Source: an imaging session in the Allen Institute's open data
# A grating changes which synapses are active, but hardly their total

A full-contrast pattern sweeping across the whole screen might be expected to flood a dendrite in visual cortex with excitation. In the four stretches of dendrite watched here, it did not. Half of their glutamate release sites were driven by some direction of motion, a few so strongly that their signal more than doubled. But three in ten were active in front of an empty screen and were turned down by gratings. The gains and losses almost cancelled, and the summed signal stayed, on average, within about 1% of its resting level.

The largest change in the total came when the grating disappeared. The driven inputs stopped at once, the suppressed inputs took two seconds to return, and in between the dendrites received less glutamate than they did either at rest or during the stimulus.

## The system and the experiment

An excitatory neuron in primary visual cortex collects thousands of synapses, most of them on small protrusions called spines. The axons that supply them come from nearby cortical cells, from the thalamus and from other cortical areas. Each can release glutamate when its parent cell fires. The fluorescent sensor iGluSnFR4s, placed on the receiving neuron's surface, lights up where that glutamate lands and fades in about 150 ms (Aggarwal et al., 2025, Nature Methods). It reports what the dendrite is offered, before receptors and inhibition determine the effect.

This session followed four spiny stretches of dendrite, here called A to D, totalling about 280 µm. They lay about 135 µm deep, in upper layer 2/3, in a 13-month-old male mouse. Their spines suggest pyramidal cells, but whether they belong to one neuron or several is unknown. A and B were imaged in one field and C and D in another, simultaneously. A second sensor, for calcium, gave no usable signal, so the neurons' own output is unknown too.

The mouse was head-fixed on a running disc and had no task. For about 19 minutes it saw gratings drifting in eight directions, at two stripes per second. Each lasted 2 s and was followed by a 1 s gap, or 2.6 s after every ninth trial. Every direction appeared 40 times, as did a blank trial with no grating.

Of 536 candidate spots, 260 carried clear glutamate signals and are called sites below. Most of the others lay off the dendrites and held little but noise. A site approximates a synapse, although close neighbours share signal. "Rest" means the late part of a blank trial, 2 to 4 s after the last grating. Responses are percentages of a site's fluorescence. This includes the sensor's glow without glutamate, so they understate proportional changes in release.

## 1. Each grating drives a small, sharply tuned set of inputs

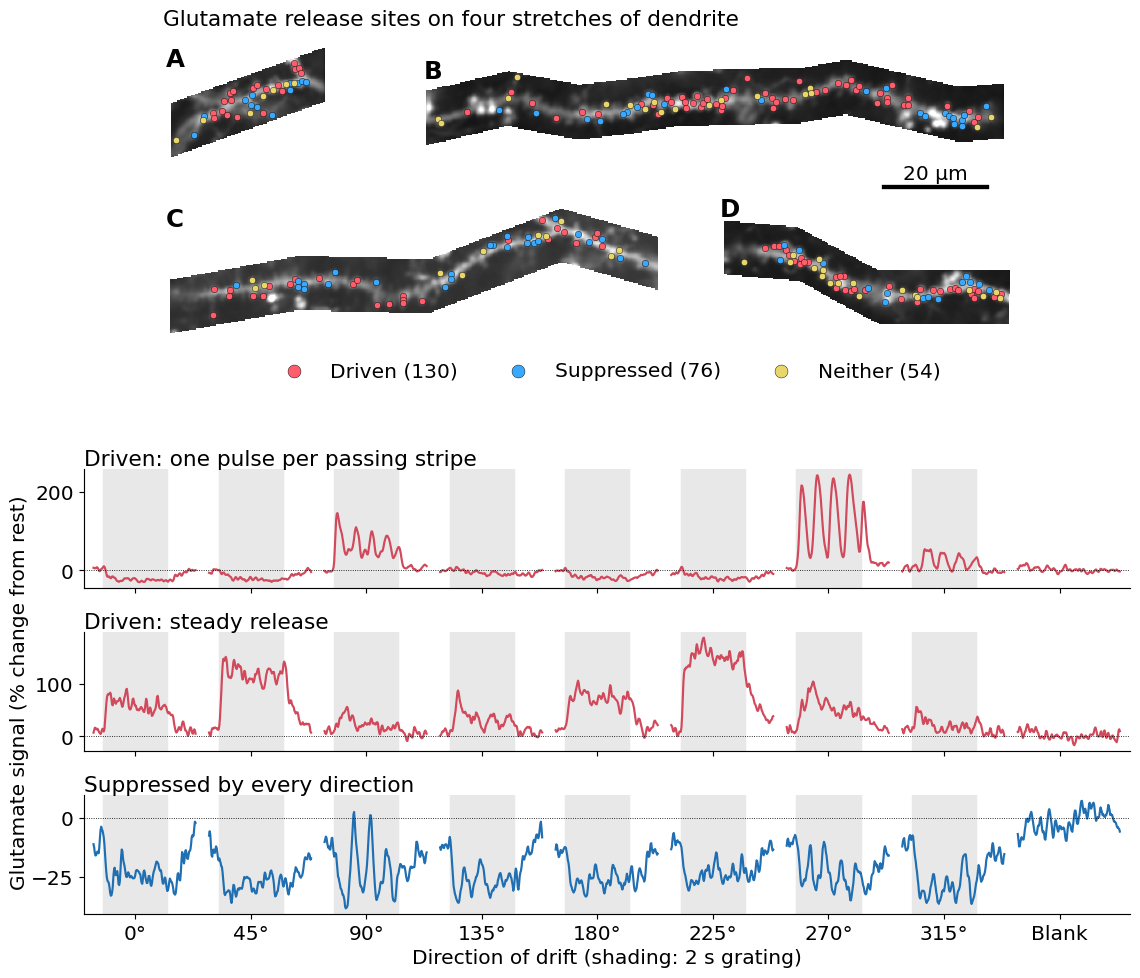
The map shows the four stretches, and the traces show trial averages from three strongly responding sites. Direction mattered at 212 of the 260 sites (82%), against 4 of 190 dim spots off the dendrites. At 130 sites, at least one direction raised glutamate clearly above rest. These are the driven sites.

Their best direction raised the signal by a median of 21%, and by 150% at the strongest site. Turning the grating by 45° left only about a fifth of that response. Reversing it left half, and a grating at right angles gave nothing. For any one direction, a tenth of all sites supplied about 60% of the added glutamate.

This much is expected of visual cortex. The narrow tuning suggests that most of these axons come from orientation-selective cortical neurons, though the recording cannot identify their source.

## 2. Three inputs in ten prefer an empty screen

Another 76 sites (29%) were driven by no direction and, on average, fell clearly below rest during gratings. Their median fall was 10% and the deepest was 27%. Shuffling the trial labels produced fewer than one such site on average. Suppression was broad: 55 of the 76 averaged below rest in all eight directions, although its depth often varied with direction.

Suppressed sites lay on every stretch, mixed among the driven ones. Many driven sites also lost glutamate when the wrong grating appeared. As a result, a typical grating lowered more sites (32%) than it raised (21%).

Brain movement or a change in blood flow would be hard put to produce this. Suppression was half complete in about 0.1 s, nearly as fast as excitation, and sites a few micrometres apart moved in opposite directions. Dim spots off the dendrites fell by only 1%. Nor was it a shadow cast by bright neighbours, since the 18 suppressed sites with no driven site within 3 µm fell just as far. When only sites at least 2 µm apart were counted, 52% were driven and 27% suppressed.

The likely explanation is that these axons fire spontaneously and that a large, strong grating quiets their parent cells. Other work offers a candidate. Layer 2/3 contains many pyramidal neurons that prefer low contrast, in a circuit where two classes of inhibitory cell, VIP and somatostatin, have opposite contrast preferences (Millman et al., 2020, eLife). That such neurons supply these synapses is a guess. They could also be ordinary tuned cells that would respond to a smaller or finer pattern, and only one kind of grating was tried. Indeed, about two thirds of the suppressed sites still pulsed with the passing stripes in some direction, as the example above does at 90°.

## 3. The gains and the losses cancel

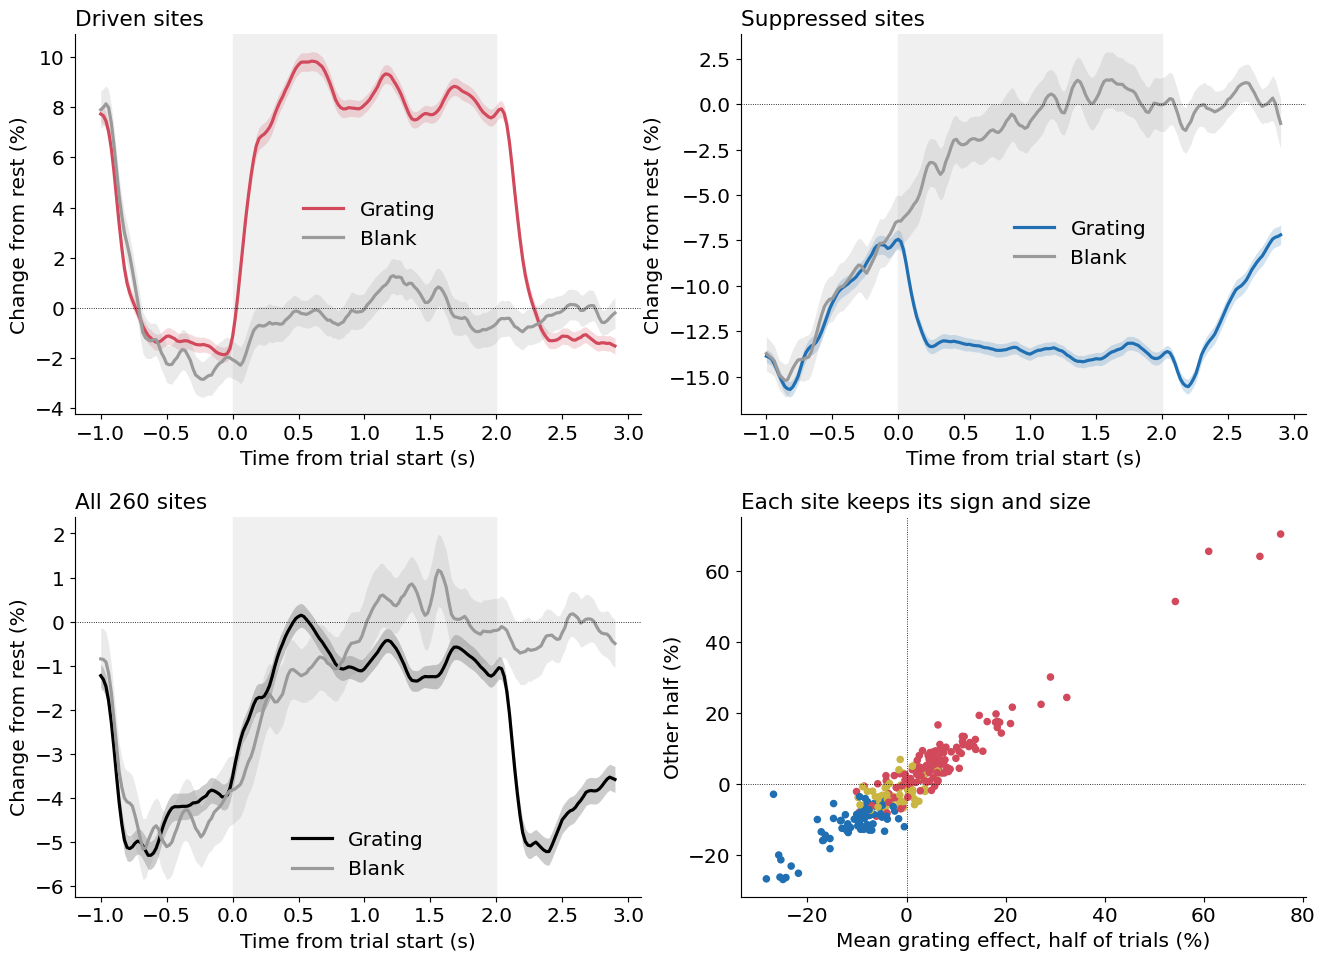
The upper panels follow the clearest driven and suppressed sites, chosen on half of the trials and measured on the other half. Each trace begins as the previous grating ends. The lower left panel averages all sites. The lower right shows that a site's mean response is a stable property, repeating between halves with a correlation of 0.95.

Averaged over directions, the 130 driven sites rose by 6.6% and the 76 suppressed sites fell by 12.5%. The remaining 54 fell by 2%. The net change was −0.8%, with a 95% confidence interval from −1.7% to +0.1%. No single direction moved the total by as much as 2%. Taken separately, three stretches stayed within 1% of rest on average, while C lost 2.6%.

The information therefore lay in which sites were active. From the pattern across sites, the direction could be read correctly on 319 of 320 held-out trials, and twenty random sites sufficed for 76%. The total alone gave 17%, where guessing gives 12.5%.

The balance does not depend on which sites were selected. The fluorescence of the entire imaged area changed by +0.2% in one field and −2.3% in the other. But the balance is approximate. Counting only sharp release-like transients gave a small gain of about 4%. The first three passes through the stimuli also showed gains of 1 to 4%. And a sensor that saturates would understate the strongest bursts.

One possible cause is a strong form of normalisation, in which inhibition holds a population's total activity steady while its best-matched cells take a larger share. If the supplying population works that way, a dendrite that samples it broadly inherits a nearly constant total. With only one contrast tested, the balance could also be a coincidence. Nor need equal glutamate mean equal current. The driven synapses could be the stronger ones, and the neuron could respond vigorously to the exchange.

## 4. The resting inputs return slowly and leave a trough

When a grating ended, the driven sites lost half their signal in about 0.16 s, roughly as fast as the sensor can fade. The suppressed sites did not rebound. They sank slightly further for 0.2 s and then recovered with a time constant of 0.84 s (confidence interval 0.6 to 1.2 s), reaching rest about 2 s after the grating. That is five times slower than the sensor.

Between 0.2 and 0.6 s after a grating, the total signal lay 5.0% below rest (interval 4.2 to 5.8%). The trough appeared on all four stretches and was just as deep when the mouse sat still. Spots off the dendrites and naturally fluorescent granules in the tissue were also about 2% dimmer by then, perhaps through a rise in blood flow. That leaves about 3% as a clear loss of glutamate.

The usual 1 s gap was thus too short for the circuit to reset. Just before the next grating, the clearest suppressed sites were still almost 9% below rest. Compared with that moment, gratings seem to raise the total by 3%. Yet over the same interval on blank trials it climbed by 4% with no stimulus at all. The apparent net response to a grating is no larger than the recovery from the previous one, and it vanished (−0.3%) when the grating followed a longer pause.

This memory belonged mainly to the suppressed inputs. Driven sites responded about equally to their best direction whether the previous trial had been a grating or a blank. The advantage after a blank was around 5%, within chance, though up to 15% could have been missed. A preceding grating of the same orientation, moving the opposite way, did not weaken them either. They also held their response to the end of each grating. Over the whole session their best response declined by about a sixth, perhaps through habituation or bleaching, while suppression stayed as deep as before.

The slow return could reflect long-lasting inhibition, adaptation earlier in the visual pathway, or the time a recurrent network needs to rebuild its own activity. Simple exhaustion of vesicles fits poorly, because the slowest synapses to recover were those that had been releasing least.

## 5. A dendrite mixes orientations and timings

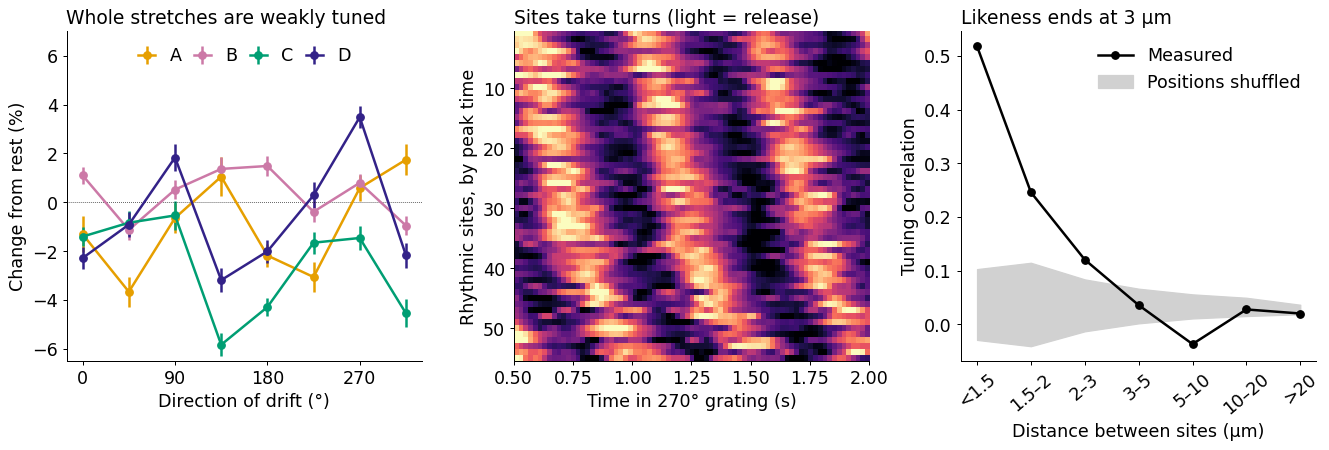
Summing along a stretch removed most of the selectivity (left panel). Best and worst directions differed by 27 percentage points at a typical driven site, but by only 3 to 7 points for a whole stretch. The remaining biases were repeatable. A favoured the 135°–315° axis, C and D leaned towards the 90°–270° axis, and B was nearly flat. But allowing for the signal that neighbouring sites share, the stretches differed no more than random assortments of inputs would (p about 0.3).

Timing was mixed as well. Of the 130 driven sites, 100 pulsed in step with the passing stripes at their best direction, as the axon of a classical simple cell would. A few of the strongest released steadily, like complex cells. The pulsing sites peaked at different points in the half-second cycle, so for a typical direction only 23% of their combined rhythm survived summation. The middle panel shows the direction with the best alignment, where 42% survived. The probable cause is that the supplying cells look at slightly different places, or prefer opposite contrasts, so that a stripe excites them in turn.

Similar inputs did not form long clusters (right panel). Sites less than 1.5 µm apart had similar tuning, with a correlation of 0.52, but by 3 to 5 µm the likeness was at chance. The slight dip at 5 to 10 µm is not secure, because the grey band treats close neighbours as independent. Shared light and spreading glutamate could explain all of the short-range likeness. Earlier studies also found no local clustering by orientation in mouse visual cortex, in contrast to the ferret, although neighbouring synapses did view overlapping parts of the scene (summarised by Kirchner and Gjorgjieva, 2021, Nature Communications).

## 6. The suppressed inputs fluctuate together at rest

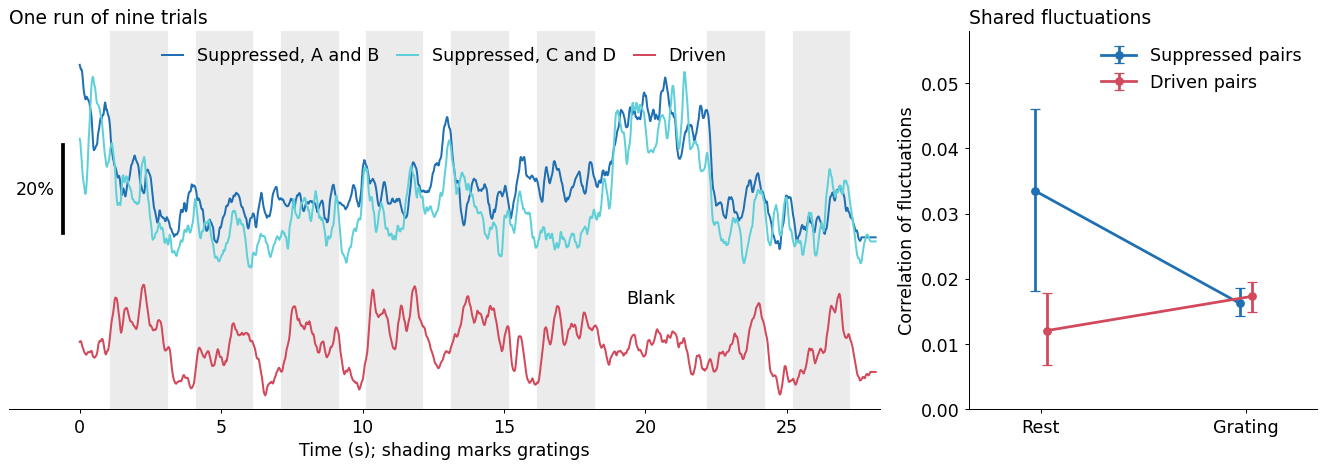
The left panel shows an especially clear run of trials. Suppressed sites in the two separately imaged fields rise together during the blank and drop together when the gratings resume.

Individual sites were nearly independent. With the average stimulus response removed, pairs more than 5 µm apart had a correlation of only 0.015, a figure that detection noise pushes down. But weak correlations add up. The total fluctuated about twice as much as independent sites would allow, and the totals in the two fields correlated at about 0.55. That fell only to about 0.5 once disc movement and image motion were accounted for.

At rest, the suppressed sites were the more closely coupled group (right panel). Their pairwise correlation was 0.034, against 0.012 among driven sites. Gratings halved it to 0.016, while the driven sites' correlation edged up to 0.017. Across all sites, shared variability did not change. The fall among suppressed sites resembles the familiar calming of cortical variability by a stimulus (see Hennequin et al., 2018, Neuron), but part of it arises because noise hides more of a quiet site's signal. Driven sites, too, were less correlated when a grating lowered them (0.015) than when it raised them (0.024).

The resting value depends on slow swings across only 40 blanks, and without the four most extreme it was 0.020. But the contrast between the groups held in both halves of the session, and also in the half minute before the first grating (0.045 against 0.024).

One reading is that the suppressed axons come from an assembly that carries the cortex's ongoing activity, and that a stimulus hands the dendrite over to other cells. In the auditory cortex of awake mice, ongoing and evoked activity do use distinct assemblies (Filipchuk et al., 2022, Nature Neuroscience). Slow changes in arousal could supply the common drive, and no pupil measurement was available to test this.

## 7. Strong inputs vary from stripe to stripe, in runs

The 44 most strongly pulsing sites were large enough to follow one stripe at a time. At its best direction, the median site gave a clear pulse on 67% of cycles, by a threshold that resting activity crossed 5% of the time. Sites ranged from 18% to 99%. Most of the other cycles held a smaller pulse. Only 5% of cycles fell below the site's median resting level, which suggests that it missed at most about one stripe in ten outright. The pulse varied from cycle to cycle by about three quarters of its mean size, roughly twice the fluctuation at rest.

A large pulse tended to be followed by another large one, with a correlation of 0.39 between successive cycles. The likeness lasted through a grating but was gone by the next showing of that direction. The last pulse of a grating was typically as large as the first. If depletion of vesicles dominated, a large release should weaken the next. The runs suggest instead that the presynaptic cell's responsiveness varies over a second or more, although the sensor cannot separate changes in firing from changes in release.

## 8. Movement lifts both kinds of input

The mouse mostly sat still. It moved the disc in 13 short bouts, covering about 5% of the session, often rocking it back and forth. Twelve bouts overlapped gratings. During these, driven sites shown their best direction gained an extra 6.5%. Those shown a grating at right angles gained 3.5%, and suppressed sites gained 3 to 4%. Each group rose in 11 of the 12 bouts, while spots off the dendrites changed by less than 1%.

Movement therefore did what gratings did not, and raised the total. A general increase in cortical firing with arousal is the probable cause. The larger gain at the best direction was not statistically secure, and with so few bouts some contribution from tissue motion cannot be excluded.

## What this session adds

In this one mouse, the dendrites were already receiving substantial input before any pattern appeared. A grating replaced part of that input with a sparse, tuned set within a fraction of a second, and the resting input took two seconds to come back. Other dendrites, smaller stimuli or a running animal may strike a different balance. For these dendrites, the sum of glutamate said little about the stimulus. If their neurons are sharply tuned, that tuning probably depends on the strengths of particular synapses, on their coincidence in time, on inhibition, or on branches that were not in view.

